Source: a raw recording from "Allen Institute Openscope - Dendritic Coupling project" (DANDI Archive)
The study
Awake, head-fixed mice, free to run on a wheel, watch Gabor-patch sequences and natural movies whose patterns are violated in later sessions. Two depths of visual cortex are imaged at once to ask whether coupling between apical dendrites and cell bodies depends on how well visual input matches predictions.

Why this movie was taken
It is one of many recordings in the collection, an excerpt with no pattern violations. The female mouse (662470, Rbp4-Cre;Camk2a-tTA;Ai93, 88 days old) expresses GCaMP6f in layer 5 pyramidal neurons of primary visual cortex; brightening reports calcium rises with activity. Two-photon; left panel: nominal 14 µm depth, aimed at apical dendrites; right: 347 µm, aimed at cell bodies. Bright cells can ghost at the same spot in the other panel (crosstalk). Blank screen 0 to 9.8 s, then Gabor sequences to 50.2 s: four 0.3 s images and a 0.3 s blank, repeating every 1.5 s. Recorded mean running speed is 0 cm/s throughout. Each of 160 frames averages 3 raw frames (9.5 Hz), about 0.32 s, so single-image timing is blurred. The authors motion-corrected and denoised the data; contrast is fixed, set separately per panel. Scale not recorded.

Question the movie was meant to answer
What activity, if any, appears in each plane during blank screen and regular Gabor sequences, and how do the planes compare?

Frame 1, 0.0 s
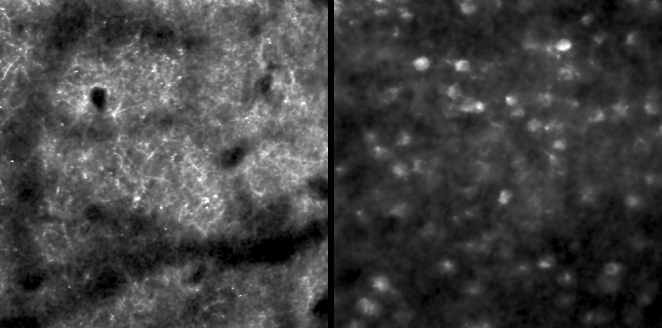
Layer 5 pyramidal neurons, the main output cells of visual cortex, span both planes. Their cell bodies sit deep, and each sends an apical trunk toward the surface that branches into a tuft in layer 1. In other work, basal and near-somatic dendrites receive much of the feedforward drive, while tufts receive feedback that may carry predictions. Tuft calcium can come from local dendritic spikes or from action potentials travelling back from the soma, so comparing the depths tests how tightly the two compartments are coupled.

The mouse is sitting still before a blank screen, so any activity now is ongoing rather than evoked by the Gabors. Near the surface, the GCaMP6f-filled tufts form a dense felt of thin branches and bright points, probably spines or dendrites cut crosswise. Unlabelled blood vessels interrupt it as a broad dark band and round holes. In the deep plane, scattered somata stand out from dim neuropil, and small spots and streaks between them are probably passing dendrites. A few somata are much brighter than their neighbours, but one frame cannot separate firing from high indicator expression or resting calcium. Nor can branches be matched to their parent cells here, so this frame serves as the baseline.

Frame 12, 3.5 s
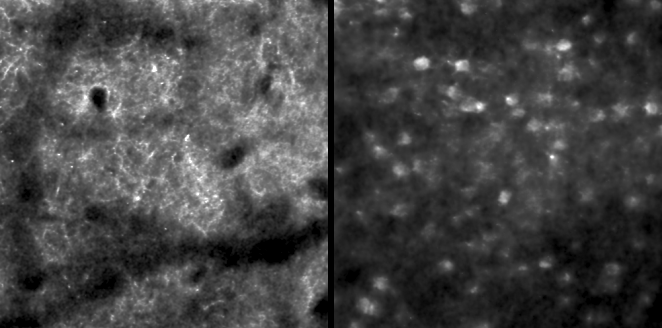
A few layer 5 neurons are active spontaneously while most of the network stays quiet: the screen is still blank and the mouse is still, so Gabor input cannot be the cause. In the deep plane, a ring-shaped soma in the dim lower region flares at 0.3 s and is near baseline by 1.3 s. A star-shaped cell toward the lateral edge rises modestly at 0.6 to 0.9 s, and its neighbour at the edge brightens sharply between 3.2 and 3.5 s. Short bursts of spikes opening voltage-gated calcium channels probably explain each. A much smaller spot beneath a neighbouring soma also jumps by 3.5 s; its size suggests a dendrite cut crosswise, perhaps an apical trunk. Most other somata, including the brightest, hold steady, so their brightness probably reflects expression or resting calcium more than ongoing firing.

In the tuft plane, a few points between the vessels light up by 3.5 s, while a cluster of points that peaked at 0.3 s has dimmed, as decaying calcium would. The newly bright sites do not align across planes, which argues against crosstalk. Their similar timing does not show that they belong to the same cells.

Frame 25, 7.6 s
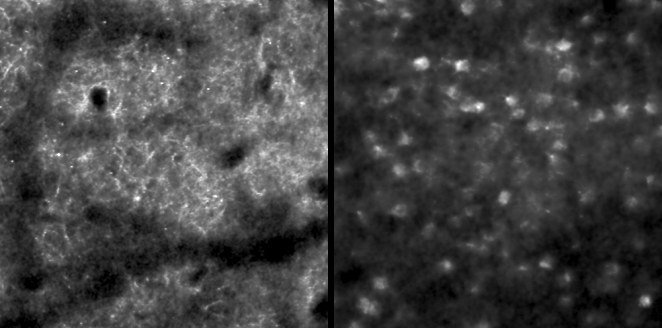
Spontaneous firing passes from one layer 5 neuron to another instead of recruiting the population together, still with a blank screen and no running. The soma at the lateral edge peaks at 3.8 s and fades over about three seconds. A soma in the lower half of the plane flares alone at 4.7 to 5.0 s. The edge cell's star-shaped neighbour flares at 5.7 to 6.3 s and has lost over half of that rise by 6.9 s. A fourth soma, near the field's lower corner, rises at 7.3 s and is brightest at 7.6 s. Each rise probably reflects a separate burst of spikes. The declines fit calcium clearance and GCaMP6f unbinding, and the order alone does not show that one cell drives the next. The small spot, probably a dendrite, loses most of its signal by 4.1 s, much faster than the edge soma, as a thin process would.

Tuft signals are briefer and more local. A string of points along one side of the central tuft is lit together at 3.8 s and drops by 4.1 s, as if sites on one dendrite shared an event. A lone point across the tuft plane peaks with the edge soma at 3.8 s but does not overlie it, so crosstalk is unlikely; one match cannot show coupling. A few scattered points flash at 6.9 s. No tuft-wide rise accompanies the somatic flares, though these cells' tufts may lie outside the imaged area.

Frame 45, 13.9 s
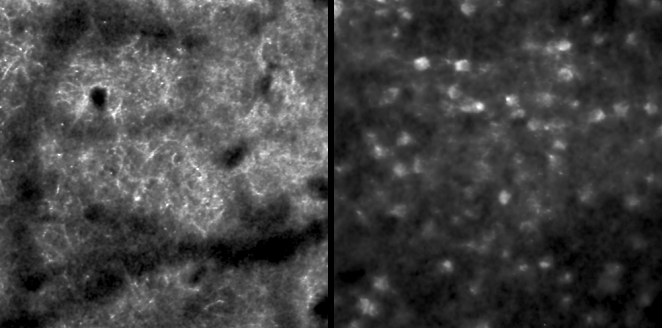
The start of the Gabor sequences at 9.8 s does not recruit the layer 5 population, but it falls within a small run of single-cell bursts. The corner soma has faded by 8.2 s, so its burst was brief. Just before onset, at 9.5 s, a faint soma far across the deep plane flares strongly as a ring, as expected when GCaMP6f is excluded from the nucleus. The screen was still blank, so no Gabor caused it. At 10.1 to 10.4 s, just after onset, two somata rise together: one beneath the central group and one near the lower edge, both largely faded by 10.7 s. Another soma is bright at 11.7 s and nearly back to baseline by 12.3 s. Short spike bursts probably explain each.

The pair after onset could be driven by Gabors matching their receptive fields, but neither cell flares after the restarts at 11.3 and 12.8 s, so one coincidence cannot distinguish this from spontaneous firing. In the tufts, one short central dendrite brightens from 9.8 s, peaks at 10.1 s and fades with the two somata. It overlies neither, which argues against crosstalk, and its branch neighbours stay dim, so a local event or weak back-propagation is possible. No tuft flare accompanies the 11.7 s somatic event.

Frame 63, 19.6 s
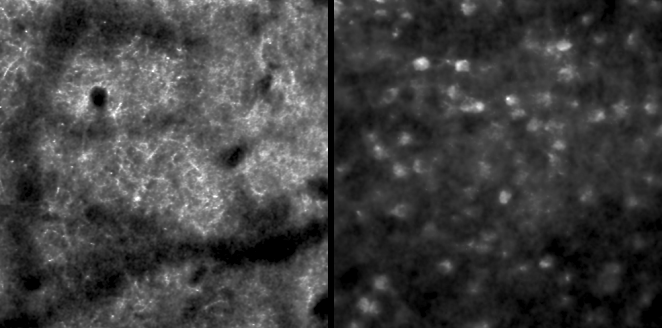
Layer 5 neurons keep firing singly or in small coincidences through nearly four more Gabor cycles. A soma that is bright at rest rises modestly at 14.8 to 15.1 s. At 16.1 to 16.4 s a soma near the deep plane's lower corner flares about as strongly as the 11.7 s cell did, and a distant soma rises more weakly in the same frames; both are mostly faded by 16.7 s. A cell toward the lateral edge follows at 18.6 to 18.9 s. Short spike bursts are the likely cause. Most somata hold their baseline brightness and none of these cells flares again at the next restart, so the repeated images are not visibly recruiting the population.

In the tuft plane, a few neighbouring points are faintly raised at 14.8 s, bright at 15.5 to 15.8 s and largely faded by 16.7 s. A small patch beside the oblique vessel then brightens at 18.6 to 18.9 s and is gone by 19.3 s. Such confined, short-lived signals probably reflect calcium entry into spines or short dendrite segments, through synaptic input or a local spike, but a burst in an unseen parent soma remains possible. The first cluster lies almost over a bright deep soma, so crosstalk needs considering, yet that soma does not flare and the points are much smaller. The second coincides with the cell toward the lateral edge, but one overlap cannot show coupling.

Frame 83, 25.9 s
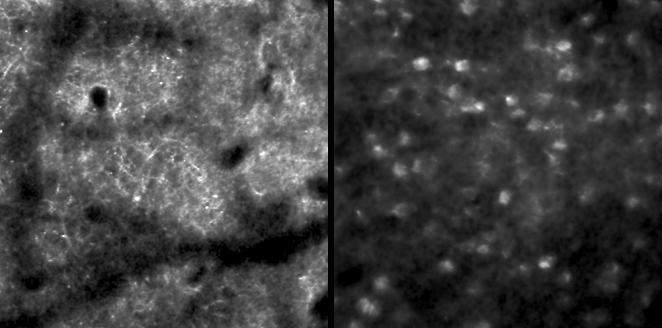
Somatic firing continues through this interval, still in single layer 5 neurons taking turns. A soma at the plane's margin flares at 20.8 to 21.1 s, and one between the central group and the lateral edge flares more strongly at 22.1 s, fading over the next second. After a quieter stretch, a cell beside the lower neuropil brightens at 24.6 s and one in the small group toward the opposite side at 24.9 s; both have largely faded by 25.6 s. By 25.9 s another soma, near the lower edge, is rising. Short, separate spike bursts are the likely cause. The 22.1 s burst begins around the 21.8 s restart and the 24.6 s burst just before the next but one, so these cells show no shared locking to the sequence.

In the tufts, isolated points flash, including two in the central region at 21.8 to 22.1 s, as the strongest somatic burst begins, and a few near the round vessel at 24.9 s. A short stretch of dendrite beside the oblique vessel brightens at 25.2 to 25.6 s and fades by 25.9 s, probably from local calcium entry. None overlies a flaring soma, and there is no overall rise. A long arching branch in the central tuft stands out gradually through the interval. Calcium along the branch could explain this, but its slow emergence would also fit a slight focus shift, so I would not pair it with the somatic bursts.

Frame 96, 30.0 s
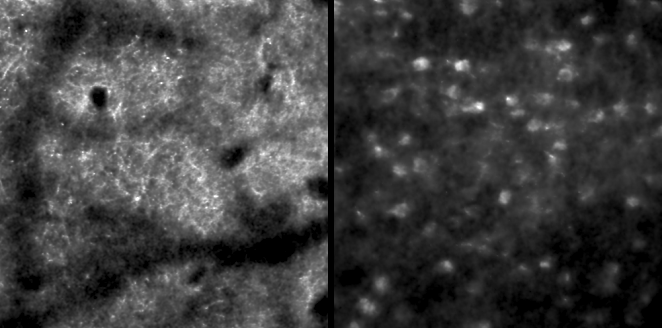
Layer 5 cells keep firing mostly in turn: after the lower-edge soma already rising at 25.9 s peaks at 26.2 s, three widely separated somata peak within about 2 s. A soma in the central group, already bright at rest, flares strongly at 27.5 s and has lost most of that rise by 28.4 s; a nearby cell in the same group rises more weakly with it. A distant soma near the upper corner jumps at 28.1 s, peaks at 28.4 s and fades from 28.7 s, and another near the lateral edge follows at 29.0 to 29.4 s and is fading by 30.0 s. The first flare fits a short spike burst followed by calcium clearance. That cell shows only one such peak across almost three Gabor cycles, so if the images drive it, they do so unreliably.

The tufts show no overall rise and no matching flash during the strongest somatic event, though its own tuft may lie elsewhere. The arching branch fades, a vessel changes outline, and one deep soma looks more hollow while fine processes replace another. Together these favour a small depth shift over calcium loss for those slower changes.

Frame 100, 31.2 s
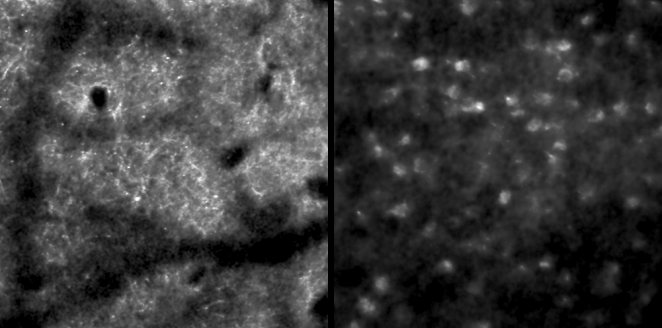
The layer 5 population becomes quieter: the earlier somatic bursts are winding down and only one new cell rises. The soma near the lateral edge and the one near the upper corner, both raised at 30.0 s, dim steadily to 31.2 s. This gradual decline fits calcium clearance and GCaMP6f unbinding after spiking stops. Meanwhile a soma on the opposite side brightens slowly from 30.3 s, peaks modestly at 30.9 s and is back near baseline by 31.2 s, probably after a few spikes. The deep neuropil darkens slightly, perhaps because diffuse activity in dendrites and axons is falling. The tuft plane also dims a little, so less out-of-focus light or a small depth shift could do the same. The brightest soma in the central group stays near its resting level.

By the nominal timing, this interval spans the end of one Gabor sequence, its blank and the start of the next. No population response marks that restart, although averaging could hide weak or brief ones. The tufts show no shared rise either. A branch beside a vessel looks crisper while a deep soma looks more ring-like, which probably reflects continuing focus drift rather than coupled activity.

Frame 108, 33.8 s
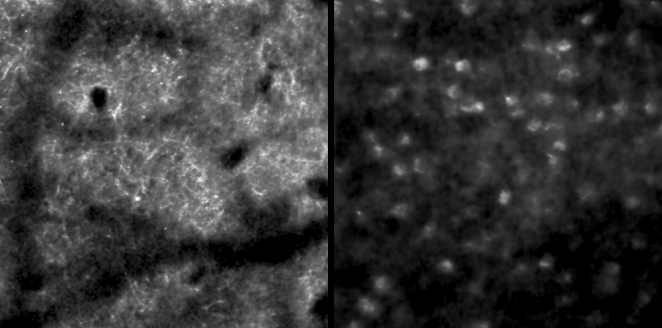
One layer 5 neuron breaks the quiet stretch: the same upper-corner soma that burst at 28.1 to 28.4 s brightens slightly at 32.5 s, flares at 32.8 s and has lost most of that rise by 33.5 s. A brief spike burst followed by calcium clearance probably explains it. Both bursts come roughly 0.3 to 0.6 s after a nominal restart, but the two restarts between them drew none, so locking to the images is possible yet unsupported. Elsewhere the somata hold steady or fade, including one in the central group, and the diffuse signal of both planes sinks to its lowest so far by 33.8 s. Falling activity in fine dendrites and axons could do this, but so could a depth shift.

In the tufts, a short stretch of dendrite near the round vessel brightens at 32.5 to 32.8 s and fades by 33.8 s. Such a confined signal suggests local calcium entry, perhaps from synaptic input or a local spike. It nearly coincides with the somatic flare but lies far from it laterally, which argues against crosstalk. One overlap without a traced connection cannot show coupling, and the surrounding tufts do not rise with it.

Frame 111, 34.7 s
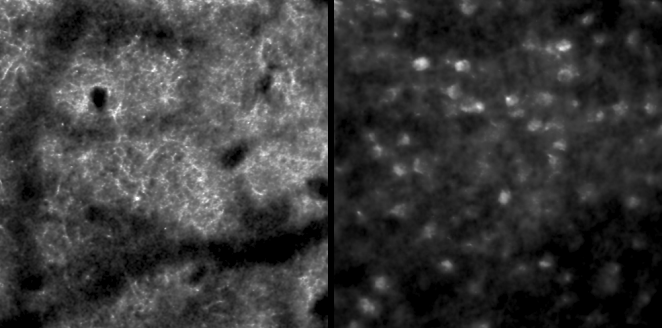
Layer 5 returns to quiet after the corner cell's burst: no soma in the deep plane clearly flares, and most hold their brightness from 33.8 to 34.7 s. By nominal timing, a new Gabor sequence begins near 33.8 s, so this stretch covers roughly its first three images. Sequence onset again draws no visible population response, and the cell that fired early in the preceding sequence does not flare again, which further weakens the case for locking to the images. Weak or sparse spiking could still be lost in the averaging.

The diffuse deep neuropil lifts slightly by 34.7 s and a thin process, probably a dendrite, becomes easier to see near a bright soma. Both changes are small enough to fit a slight depth shift as well as calcium entry. The tufts keep their mosaic of branches and points, with no shared rise, so neither compartment offers an event with which to test coupling here.

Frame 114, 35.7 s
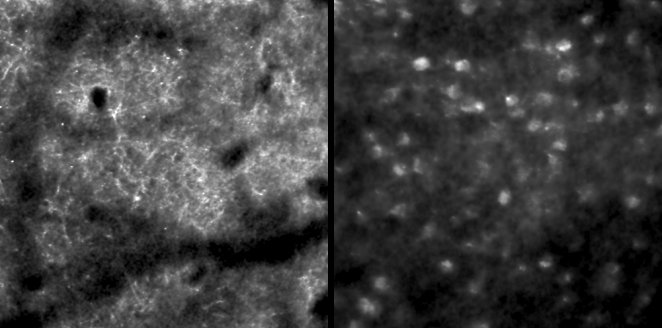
The layer 5 population stays quiet across another sequence boundary: by nominal timing, the last image, the blank and the next restart at about 35.3 s. No deep soma clearly flares. One in the lower half of the plane fades by 35.3 s, and another near the far edge looks only slightly brighter by 35.7 s, a change too small to count confidently as spiking. The restart again draws no shared response, so any drive from these repeated images is too weak, sparse or brief to show here.

In the tufts, several isolated points beside the broad vessel at the lateral edge stand out more by 35.3 to 35.7 s, while the branching mosaic around them holds. They could be spines or small dendrite cross-sections taking up calcium. Because separate points sharpen without an obvious peak and decay, a slight depth shift is at least as likely. They have no clear somatic counterpart, so this interval offers no evidence of coupling.

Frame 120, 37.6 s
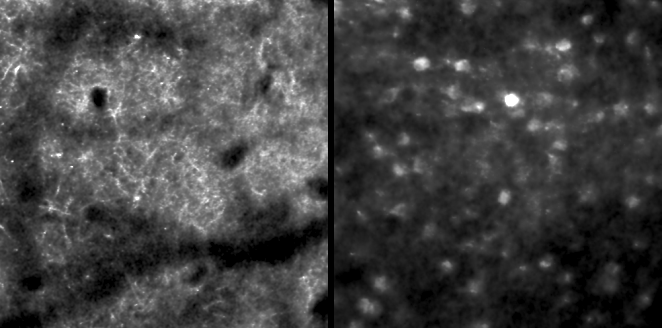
A layer 5 neuron in the central group fires the strongest burst of this interval: its soma starts to rise at 36.9 s, is bright at 37.2 s and brighter still at 37.6 s. The continuing rise suggests sustained or repeated spiking, though display saturation hides its true size. Before it, the upper-corner soma brightens at 36.3 to 36.6 s, this time late in a Gabor sequence, and fades by 36.9 s, so again cells fire in turn. The central burst follows the sequence restart at about 36.8 s, but one flare cannot establish visual drive, and its close neighbours do not join in.

In the tufts, a branched stretch at the lateral edge lights up from 36.9 s, clearest at 37.2 s, then dims by 37.6 s; a second stretch farther along that edge follows the same course. Connected branches brightening together suggest a dendritic spike or a back-propagating burst rather than single-spine input. Their fading while the distant soma is still rising makes that soma an unlikely simple source. A bright point beside the upper vessel peaks at 37.6 s with the central soma but well away from it, so crosstalk does not explain it. A faint spot directly over that soma does rise with it from 37.2 s and probably is crosstalk.

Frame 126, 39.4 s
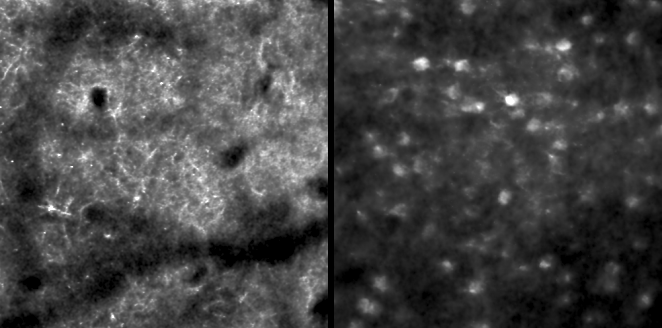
A tuft dendrite lights up twice here, while layer 5 somata fire in an overlapping sequence. Near the lateral edge, a star-shaped set of connected branches brightens at 37.9 to 38.2 s, fades by 39.1 s and lights up again by 39.4 s. A spot beside the broad vessel follows roughly the same course. Repeated calcium entry across joined branches suggests dendritic spikes or back-propagating bursts; a depth shift would not pick out one branch set.

In the deep plane, the central soma's calcium falls after 37.6 s and rises slightly again at 39.4 s. Another bright soma in its group peaks at 38.2 s, as a soma near the lower edge flares from 37.9 s, and a cell near the far side follows at 38.5 s. None lies beneath the active branches, so crosstalk is unlikely.

Both tuft rises fall near the nominal end of a Gabor sequence, but two repeats cannot establish locking. The shared timing of tuft and somata likewise hints at coupling without showing it, since no branch can be traced to its parent.

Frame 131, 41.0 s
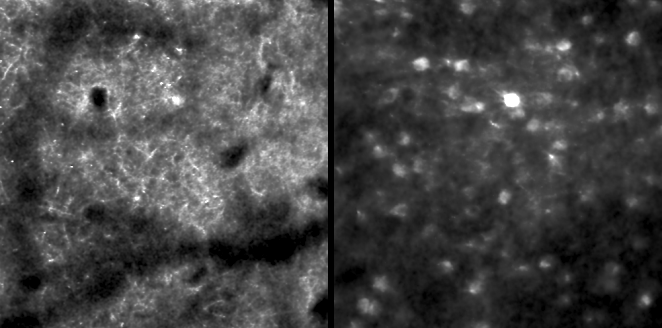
The broadest tuft activation so far accompanies the central layer 5 neuron's most sustained burst. Its soma brightens sharply by 39.8 s and stays saturated to 41.0 s, with short proximal dendrites now visible. Repeated spiking probably keeps calcium entering faster than it clears. The spot that brightens over it in the tuft plane from 39.4 to 39.8 s is best read as crosstalk, not a coupled tuft.

At 39.8 to 40.1 s several separate branch sets light up together, covering about 2% of the tuft plane: the star-shaped branches, a thin branch beyond the broad vessel, and segments near the far margins. Most fade by 40.4 s. The lower-edge soma that flared with the star near 37.9 s peaks with it again at 39.8 s, while a soma near the lower corner rises with the thin branch. This second coincidence of star and soma strengthens the case for shared input or coupling. At 39.4 s the star is already near its peak while that soma has only begun to rise, so simple back-propagation from it fits poorly, though averaging limits the order. The peaks fall at a nominal sequence restart, but most somata do not respond. A cell in the bright upper group flares at 40.1 to 40.4 s, and one near the upper corner brightens by 41.0 s.

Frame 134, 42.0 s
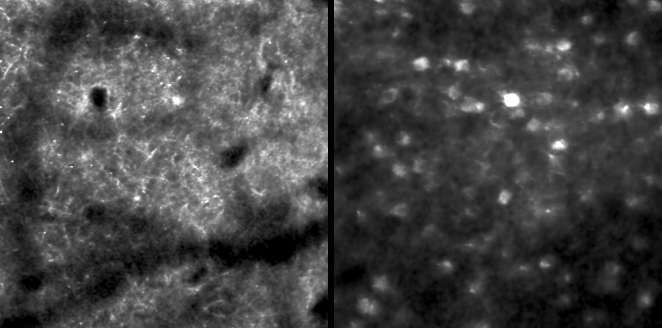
Three layer 5 neurons now fire almost together, a closer coincidence than the usual one-after-another pattern. Two neighbouring somata near the lateral edge and a third between them and the central group jump in brightness by 42.0 s; one of the edge pair had begun to rise at 41.7 s. The sharp onsets fit short spike bursts, and shared input or local connections could align them, but so could chance. By nominal timing they follow the restart near 41.3 s by about 0.7 s. Earlier restarts drew no such trio, so locking to the images remains unsupported.

The central soma stays saturated, so calcium remains high, though clipping hides whether it is still firing. The upper-corner soma fades after 41.3 s, and the lower-edge and lower-corner cells have also dimmed, as expected once spiking stops. The tufts show no broad matching rise. One isolated tuft point does flash with the edge-most soma at 42.0 s, the same point that peaked with it at 3.8 s. It lies well away from that soma, so two matches hint at a coupled or co-driven dendrite. A faint point over the other edge cell may be crosstalk, like the persistent spot over the saturated soma.

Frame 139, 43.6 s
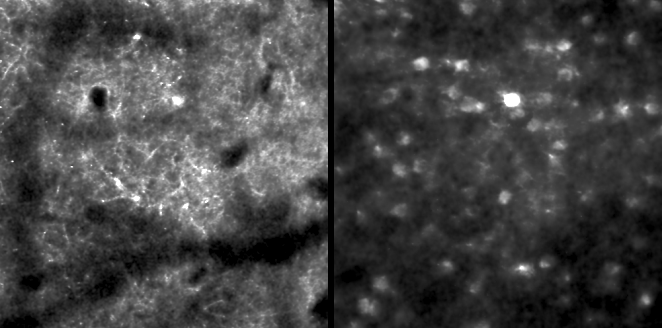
A thin tuft branch beyond the broad vessel and a deep soma near the lower corner, the pair that lit up near 40.1 s, are active together again. Both rise by 42.3 s and peak at 42.6 s. The branch has largely faded by 42.9 s, while the soma dims later. Scattered short branches, in the central tuft and near the far edge, flash at 42.6 s too. A repeated match between separated sites argues against crosstalk and strengthens the case for coupling or shared input, though nothing traces them to one cell. The match is not obligatory: this soma's blank-screen burst at 7.6 s came without any rise in the branch. The two joint events fall at different nominal phases of the Gabor cycle, so image locking fits poorly. Two of the earlier trio have dimmed by 42.6 s, but the star-shaped cell rises again to peak at 42.9 s, with a small cell in the lower neuropil.

By 43.6 s, several separate central tuft segments light up at once, perhaps parts of one tuft undergoing a dendritic spike or back-propagating burst, as a lower-edge soma flares. It is the cell that burst after Gabor onset at 10.1 to 10.4 s, when only one of these segments was lit. Their order is unresolved at 0.32 s. The central soma remains saturated, with its likely crosstalk spot.

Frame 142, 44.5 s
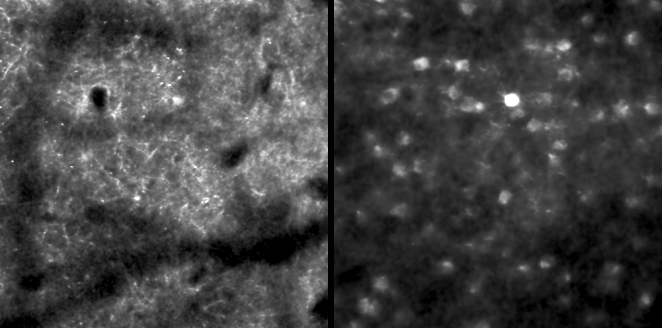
The tuft event winds down as a unit. The separate central segments that lit up at 43.6 s, along with a bright point across the vessel band, dim together by 43.9 s and are close to baseline by 44.2 s. This shared time course supports one brief dendritic spike or back-propagating burst across joined branches over independent spine inputs. The lower-edge soma stays bright at 43.9 s and fades by 44.2 s, slightly after the branches. Thin dendrites generally clear calcium faster than somata, so this lag fits a shared event but says nothing about which compartment led, or whether they belong to one cell.

The central soma remains saturated, but its likely crosstalk spot in the tuft plane, which is less clipped, weakens steadily to 44.5 s. Its calcium is therefore probably already falling, with firing slowed or stopped. A ring-shaped soma toward the lateral edge becomes slightly clearer, too little to call spiking. The nominal restart at about 44.3 s draws no visible shared response.

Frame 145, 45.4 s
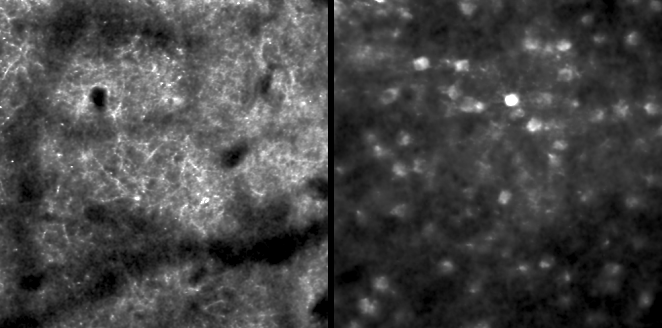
Layer 5 neurons go back to firing one after another, in brief bursts. The ring-shaped soma far across the deep plane, slightly raised at 44.5 s, flares at 44.8 s and has lost over half of that rise by 45.1 s. It is the cell that flared just before Gabor onset at 9.5 s. Such quick recovery suggests only a few spikes. A thin process below the saturated central soma, probably a dendrite, also brightens at 44.8 s and fades. Another soma near that cell then jumps at 45.4 s, as a cell further from it becomes moderately brighter from 45.1 s.

By nominal timing these rises fall at different points within one Gabor sequence, so they show no common response to an image.

In the tufts, a few points in the upper central region flash at 44.8 s and fade by 45.1 s, without a wider rise. They do not overlie the ring-shaped soma, and one coincidence cannot show coupling. The likely crosstalk spot keeps weakening, consistent with calcium continuing to clear from the saturated soma.

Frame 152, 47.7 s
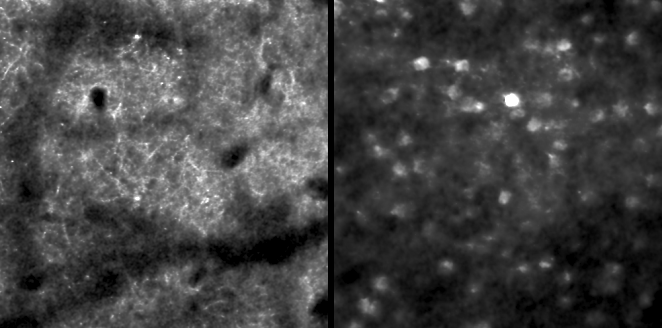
Two neighbouring layer 5 neurons take turns in the central group. The soma that jumped at 45.4 s peaks at 45.8 s, fades at 46.1 s and keeps about a third of its rise at 46.7 s, as calcium clears after a spike burst. Its rise began before the nominal restart near 45.8 s, so that restart is unlikely to have triggered it. The central soma's bright area shrinks until 47.0 s, supporting continued clearance, then grows from 47.3 to 47.7 s. Renewed firing probably adds calcium before the earlier load has cleared. The moderately bright cell further away has also dimmed.

In the tufts, a point on a thin branch beside the upper vessel lights up at 47.3 s and stays bright at 47.7 s. Its small size suggests calcium entry into a spine or short dendrite segment. It lies far from the central soma and over no flaring cell, so crosstalk does not explain it. The same point also rose with the central soma at 37.2 to 37.6 s and 39.4 to 39.8 s, so this is a third match, which hints at coupling or shared input. It flashed at 43.6 s too, while that soma was saturated, so the pairing cannot be checked there. Both rises fall near the 47.3 s restart, but this does not show visual locking, and most of both planes stays unchanged.

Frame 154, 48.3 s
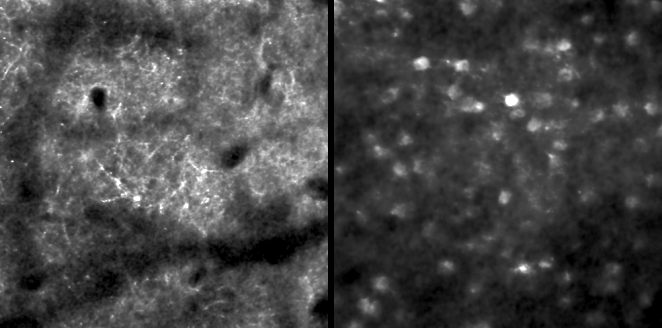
Central tuft dendrites and a layer 5 soma near the lower edge light up together, repeating the pairing seen at 43.6 s. Several separated tuft segments, including two lines converging toward a bright spot and a fork near the oblique vessel, jump together by 48.0 s and stay bright at 48.3 s. They form much the same pattern as before, which favours a dendritic spike or back-propagating burst across one tuft over scattered spine inputs. The soma jumps by 48.0 s and is brighter still at 48.3 s. Tuft and soma reach similar fractions of their peaks by 48.0 s, so this event does not show which compartment led.

The active branches do not overlie the soma, so crosstalk is unlikely. This is the cell's third burst: at 10.1 to 10.4 s it fired with only one of these segments lit, so the tuft may join to different degrees. The repeated match strengthens the case for coupling, though shared input remains possible. The three bursts begin about 0.3 to 0.8 s after a nominal restart, but the many other cycles lacked them, so image locking is unproven. The upper-vessel point fades by 48.3 s, and the central soma's bright area shrinks slightly.

